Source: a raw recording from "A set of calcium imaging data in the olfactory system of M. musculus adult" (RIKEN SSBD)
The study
In vivo two-photon GCaMP imaging at several levels of the adult mouse olfactory system, comparing activity during nasal airflow and during odors at several dilutions.

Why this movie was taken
It is one trial of a concentration series that includes guaiacol, acetophenone and blank trials. Here the label 'Gua900' is read as guaiacol 1:900. The mouse is alive and tracheotomized, with artificial sniffing at one cycle per 0.6 s (inferred). GCaMP3 reports calcium in mitral/tufted cells, inferred to be dendrites in glomeruli of the olfactory bulb. Both panels show the same 497 x 24 µm strip, 0.66 µm per pixel. Top: gray fluorescence, lightly smoothed. Bottom: dF/F against the mean of 48-53 s, 4 µm blur: black no change, red +30%, yellow +80%, white +150% or more, blue -25%, cyan -50%. There are 208 frames, 0.106 s apart, each the mean of 3 scans, covering 48.0-69.8 s of a 73 s recording. Stimulus times are not recorded; onset near 55 s is inferred from other sampled trials, and offset is unknown. There is no motion or bleaching correction, and detector offset is not subtracted. The trial was not chosen for its content and may be uneventful.

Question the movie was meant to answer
Does fluorescence along the strip change during this odor trial, and if so where, when and in which direction?

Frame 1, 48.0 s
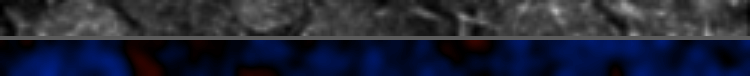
The strip crosses the glomerular layer of a living mouse's olfactory bulb, where mitral and tufted cells receive input from the nose. Each glomerulus collects axons of sensory neurons that express the same odorant receptor. These axons release glutamate onto the dendritic tufts of mitral/tufted cells, while periglomerular and short-axon cells supply inhibition. Calcium enters the tufts through glutamate receptors and voltage-gated channels, so GCaMP3 brightness follows their excitation with a lag of some hundreds of milliseconds. In other work, airflow alone drives some glomeruli, partly through mechanosensitive sensory neurons, so a tuft can be active before any odor and can later be excited or suppressed. The trial asks which tufts guaiacol shifts, and in which direction.

The tufts are now probably in their pre-odor, airflow-driven state. Rounded, mottled patches fit dendritic neuropil, dark gaps between them are probably vessels or glomerular borders, and thin bright processes look like dendrites. Calcium signal is slightly below the 48-53 s mean along most of the strip, which could be a low point in ongoing, possibly sniff-linked activity, or slow drift. The few positive patches, one along a dark gap, may reflect tissue movement rather than firing. No odor response can be claimed yet.

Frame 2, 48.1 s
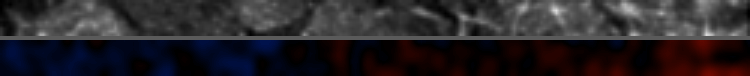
The mitral/tufted dendrites toward one end of the strip brighten within about 0.1 s. The neuropil at the far end changes most, from about 5% below the baseline mean to about 5% above it. The brightest tuft, at the opposite end, stays below the mean, though less deeply. Slow drift, suggested earlier, is too slow to explain this step.

A volley of sensory input from one artificial sniff could start such a rise, as GCaMP3 can begin to brighten within 100 ms. The gain does not grade smoothly along the strip: tufts on both sides of the dim neuropil rise, while the dim neuropil itself does not. Receptor-specific input predicts such an exception better than a tilt of the whole bulb does. The tissue shifts sideways by only about 0.1 µm or less, although pulsation or breathing in depth is not excluded. The positive patch along the dark gap has vanished; it lay at the edge of the dim neuropil and need not mark movement. If sniffing drives the rise, it should recur about every 0.6 s. This is still well before the inferred odor onset.

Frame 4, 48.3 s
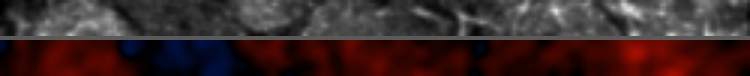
Most mitral/tufted tufts along the strip are now in a shared calcium rise, probably driven by one airflow volley reaching many glomeruli. The brightest tuft, at the end that lagged before, swings from below to above its mean in about 0.1 s and then climbs only slightly. The small rounded tuft also steps up and holds, while the tufts toward the far end, which rose first, have begun to level off or fall. In contrast, the dim neuropil between the bright tuft and the rounded one stays slightly below its mean, and its limits roughly match the dark gaps around it.

Such a glomerulus-shaped exception is what receptor-specific input predicts, and a sequence in which one end leads would fit airflow reaching different receptors at different times. The dim glomerulus may lack airflow-sensitive input, be inhibited by its neighbours, or respond later. Movement in depth may still contribute, especially at the strongest focal gain, beside a bright process and a dark gap. Changes stay modest, about 5-10% across the tufts and near 20% at that focus, and precede the inferred odor onset.

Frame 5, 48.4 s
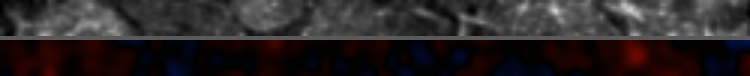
The shared rise in the mitral/tufted tufts collapses almost as fast as it began. The brightest tuft and those at the far end, all clearly above their means at 48.3 s, fall to near or slightly above baseline in about 0.1 s. The dim glomerulus shifts slightly the other way, from about 3% below its mean to close to it, so the contrast between it and its neighbours nearly disappears.

A fall of this size could still be calcium. GCaMP3 lets go of calcium with a half-time of roughly 0.13 s at 37 °C [PMC4630588], so a drop of about 5-8% of total brightness in 0.1 s is possible if airflow keeps up a larger calcium-dependent signal beneath it. Once the volley of glutamate ends, the tufts would simply relax until the next sniff. Pulsation or breathing in depth could add to the swing, but the tissue barely shifts sideways. A small focal gain persists near a bright process at the far end, weaker than before, and could reflect residual dendritic calcium. Recurrence locked to the 0.6 s sniff would support the airflow explanation.

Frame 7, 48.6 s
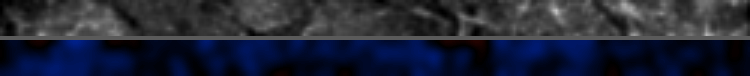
The mitral/tufted tufts drop together below their baseline means, mostly within about 0.1 s, and then stay low. The brightest tuft sinks a little further as the others hold. The dim glomerulus also ends below its mean, but only by about 3%, about half as far as the brightest, rounded and first far-side tufts. It has taken little part in the swing in either direction, so it may receive weaker airflow input. The focal gain beside the far-end process has also gone.

This low state returns about 0.6 s after the one at 48.0 s, which matches the inferred sniff period and supports airflow-driven input. In other work, sensory axons and mitral/tufted cells lock to the sniff rhythm, and mitral and tufted cells do so even without odor [PMC7378796]. One cycle cannot establish locking, however, and breathing through the tracheotomy could have a similar period. The fine processes stay equally sharp and keep their positions through the fall, so nothing here demands tissue movement, although a small depth shift cannot be excluded. The decline probably reflects calcium clearing after the volley, with or without help from local inhibition. The drop is shallow, mostly under 10%, and precedes the inferred odor onset.

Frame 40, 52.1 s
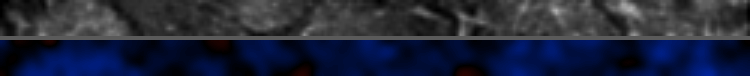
The mitral/tufted tufts have not changed state: at 52.1 s they are back in the same shallow low as at 48.6 s, with no sustained brightening or dimming before the inferred odor onset. The swing has recurred. Most tufts are low near 51.6 s, rise together at 51.8-51.9 s, then fall back within about 0.2 s. This peak comes about 3.5 s after the one at 48.3 s, close to six 0.6 s cycles, so a sniff-linked rhythm is now well supported. A blank trial of the series shows the same rhythm, so it needs no added odor.

The dim glomerulus is again the exception. Its swing is much smaller than its neighbours' and runs late: it is below its mean while they peak, and near or slightly above it as they reach their low. Weak or delayed airflow input, or inhibition from neighbours, could produce this lag. In the other tufts the rise begins beyond the far-end gap and reaches the rounded and brightest tufts last. Timing that differs between glomeruli fits receptor-specific airflow input better than one movement of the whole bulb, although a small depth movement may contribute.

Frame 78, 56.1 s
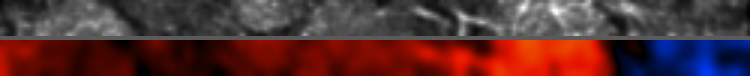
Mitral/tufted dendrites in one glomerulus, between the branched bright process and the next dark gap, have become strongly excited about 1 s after the inferred odor onset. Their calcium signal is near baseline at 55.8 s, jumps within 0.1 s to almost +30%, reaches roughly +40% at 56.0 s and has begun to fall at 56.1 s. The gain stops sharply at the dark gap while fine processes keep their places, so movement alone is unlikely. Probably, guaiacol-sensitive sensory axons are releasing glutamate onto this tuft; a blank trial of the series shows no such jump, which argues against a stronger airflow volley.

The odor period begins earlier, with a change in the sniff rhythm. From about 55.2 s the brightest and rounded tufts miss their usual peak and sink to about 14% below baseline by 55.8 s, before joining a weaker shared rise. A similar early dip in the blank suggests that switching the air stream, rather than guaiacol, reduces their airflow drive. Neuropil beyond the gap stays below baseline from 55.2 s, about 15% down by 55.7 s, with its swing much reduced. In the blank it brightens instead, so this loss is probably odor-linked. Because it precedes the neighbour's excitation, inhibition triggered by that neighbour cannot have started it; other glomeruli or reduced sensory input could.

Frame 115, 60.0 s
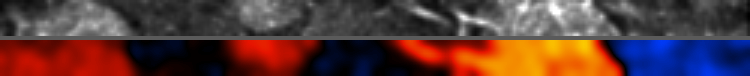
Calcium excitation has spread from one glomerulus to a glomerulus-specific set. The first responder's mitral/tufted tuft now stays above baseline through a whole cycle, swinging between about 40 and 75%, and the branched processes beside it rise with it, probably dendrites sharing its activity. The brightest and rounded tufts, only weakly raised at 56.1 s, have become moderate responders, at roughly 15-45% and above baseline even at their troughs. The gain ends at their outlines, while the dim glomerulus between them hovers near baseline. Receptor-specific guaiacol input, perhaps weaker or slower-building for these two tufts, explains this better than a tilt of the whole bulb. In a blank trial the same two tufts fall by about 12% over this period, so odor drive overcomes that loss.

The responding tufts rise within about 0.2 s and relax over about 0.3 s on each cycle, probably as sniffs renew glutamate release on a sustained calcium level. Neuropil beyond the dark gap remains 11-17% below baseline throughout, and its swing has shrunk to less than half its earlier size. A tuft losing both its mean signal and its sniff rhythm points to lost excitation or lasting inhibition. Slow focus drift would not readily flatten the rhythm in this neuropil alone, and the blank shows no such loss there.

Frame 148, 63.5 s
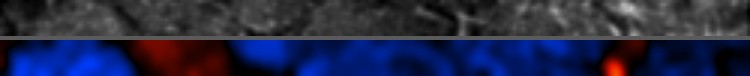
The odor-linked excitation has ended. The mitral/tufted tuft that responded first misses its next full peak after about 61.4 s and falls to baseline by 62.2 s, then settles slightly below it, and the branched processes beside it lose their gain. Guaiacol has probably been withdrawn at about 61.6 s, since the airflow effect in a blank trial ends at the same time; sensory adaptation alone would not explain so abrupt a stop. The brightest and rounded tufts go further, staying 9-20% below baseline throughout a cycle. This undershoot may reflect lingering inhibition, or adapted sensory axons that now respond less to airflow. The blank shows no undershoot, so bleaching is unlikely.

Neuropil beyond the dark gap reverses abruptly. It returns above baseline within about 0.2 s near 61.9 s and regains its full swing while its neighbour is still about 20% above baseline. This fits a transient odor-linked loss of drive rather than one-way drift, but it again separates the loss from that neighbour's excitation. The dim glomerulus is now slightly positive, perhaps released from its neighbors' inhibition. The small persistent gain at the dark gap sits on a bright process that brightened during the odor and has stayed up; it may be lasting calcium in that process, or a local shift beside a vessel. The weak shared swing persists.

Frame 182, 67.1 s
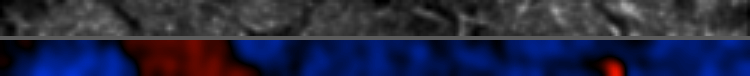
The mitral/tufted tufts stay in their post-odor state, with no second response: the tuft that responded first remains near or slightly below baseline, even at the peak of the swing. The brightest and rounded tufts are still below their pre-odor means through a whole cycle, with at most a slight recovery in the brightest. An undershoot that has now lasted about 5 s probably outlives a brief burst of GABA release, so sensory axons still adapted to guaiacol or slow inhibition are likelier. A blank trial shows no such loss, which makes bleaching an unlikely cause.

The dim glomerulus stays mildly positive, which bleaching cannot explain either. Disinhibition remains possible, and a small lasting focus shift is not excluded. The shared swing persists: neuropil beyond the dark gap peaks at 66.7 s, the brightest tuft near 66.9 s, and the dim glomerulus at 67.0-67.1 s as its neighbors fall. The same order held before the odor and recurs in the blank, so it probably reflects glomerulus-specific timing of airflow input rather than a chance movement. The process at the gap still holds its extra brightness, slowly fading.

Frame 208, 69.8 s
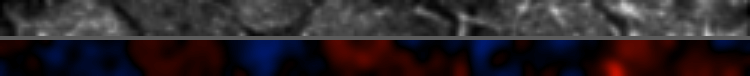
The mitral/tufted tufts end the trial in their rhythmic post-odor state. Much of the brightening since 67.1 s is a change of phase, because tufts that were falling then are now at a peak. Most sit low at 69.5-69.6 s and rise together by 69.8 s, about 0.6 s after the previous high. The first responder only returns to near baseline, so guaiacol drive has not resumed.

The undershoot may be fading unevenly: the brightest tuft now nearly reaches its pre-odor mean at peaks, while the rounded tuft stays below throughout. Recovery from adaptation or slow inhibition could explain this, and a small change of focus cannot be excluded. The dim glomerulus is weaker and patchy at its low, making its lasting gain less secure.

The stagger recurs: neuropil beyond the dark gap rises first, and the dim glomerulus stays up as its neighbors fall at 69.4 s. Glomerulus-specific sniff timing is the simplest explanation, because the order is stable, the lags change near glomerular borders, and GCaMP3 can follow falls of this size. The sustained, glomerulus-bounded gain around 56-60 s remains the strongest evidence of an odor response.

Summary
Sensory axons excite mitral/tufted dendrites glomerulus by glomerulus, and local interneurons can restrain them. From 48 to 55 s the tufts show a shallow swing that repeats every 0.6 s, matching the artificial sniff. It is probably airflow-driven calcium: each glomerulus keeps its own lag, the same lags recur in a blank trial, the tissue barely shifts sideways, and GCaMP3 releases calcium fast enough (half-time about 0.13 s at 37 °C [PMC4630588]). A small movement in depth may add to it.

From about 55.2 s the rhythm is disturbed. The brightest and rounded tufts dip, as they also do in the blank, and neuropil beyond the dark gap sinks. At about 55.9 s one glomerulus is strongly excited. Its first rise largely subsides by 56.3 s, then successive cycles build to swings between about 40 and 75-80% above baseline by about 58 s. The brightest and rounded tufts respond moderately, the dim glomerulus between them hardly changes, and neuropil beyond the gap stays about 13% below baseline. Guaiacol-evoked glutamate release, with inhibition or lost drive elsewhere, probably explains this pattern. The strong response collapses at about 61.5-62.2 s. Afterwards the moderate responders stay below baseline for several seconds, the dim glomerulus becomes mildly positive, and the swing continues to 69.8 s.

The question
Yes. Fluorescence rises most in the glomerulus between the branched bright process and the dark gap, from about 55.9 to 62.2 s. The brightest and rounded tufts rise by about 27 and 34% on average at 57-61 s. Neuropil beyond the gap falls from about 55.2 s and recovers abruptly at about 61.9 s, just as the two moderate responders drop below baseline.

The controls support guaiacol as the cause. In the blank the strong responder stays near baseline, the two moderate responders fall by about 12%, and neuropil beyond the gap rises slightly. Guaiacol at 1:8100 raises the strong responder by only about 8%, against about 59% here. Thus part of the change at 55-62 s belongs to switching the air stream or to the odor vehicle, but the excitation does not. These are single trials, stimulus times are not recorded, and uncorrected detector offset makes percentages approximate.

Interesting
1. The strong responder builds over several cycles, its 0.6 s swing grows roughly in proportion to its brightness, and the swing peaks about 50 ms earlier in the cycle than before. Meanwhile the swing beyond the gap shrinks by more than half. Sniffs may renew glutamate release onto a rising calcium level where guaiacol excites, while airflow drive is lost where it suppresses. Confidence is moderate. Changing the sniff period while imaging a calcium-insensitive marker would test it.

2. Neuropil beyond the gap falls about 0.5 s before its neighbour is excited and recovers while that neighbour is still about 20% above baseline. It also falls with acetophenone but not in the blank. The loss is therefore odor-linked, but that neighbour probably does not cause it. In other work, strong lateral inhibition comes from a few scattered glomeruli rather than from adjacent ones in general [PMC6367436]; reduced sensory input is another possibility. Confidence is moderate that it is not a focus shift, and low for the mechanism. Imaging sensory axons and blocking GABA receptors locally would separate the two.

3. The moderate responders show a longer, deeper undershoot than the strongest one, so adaptation that simply scales with drive is not enough. The blank has no undershoot, which argues against bleaching. With acetophenone at 1:900 the same two tufts are suppressed and then rebound above baseline, while the tuft it excites most undershoots. The after-effect may therefore follow each glomerulus's own recent activity, through adaptation or slow inhibition. Confidence is low to moderate. Imaging sensory axons and mitral/tufted tufts together, in repeated trials, could tell these apart.

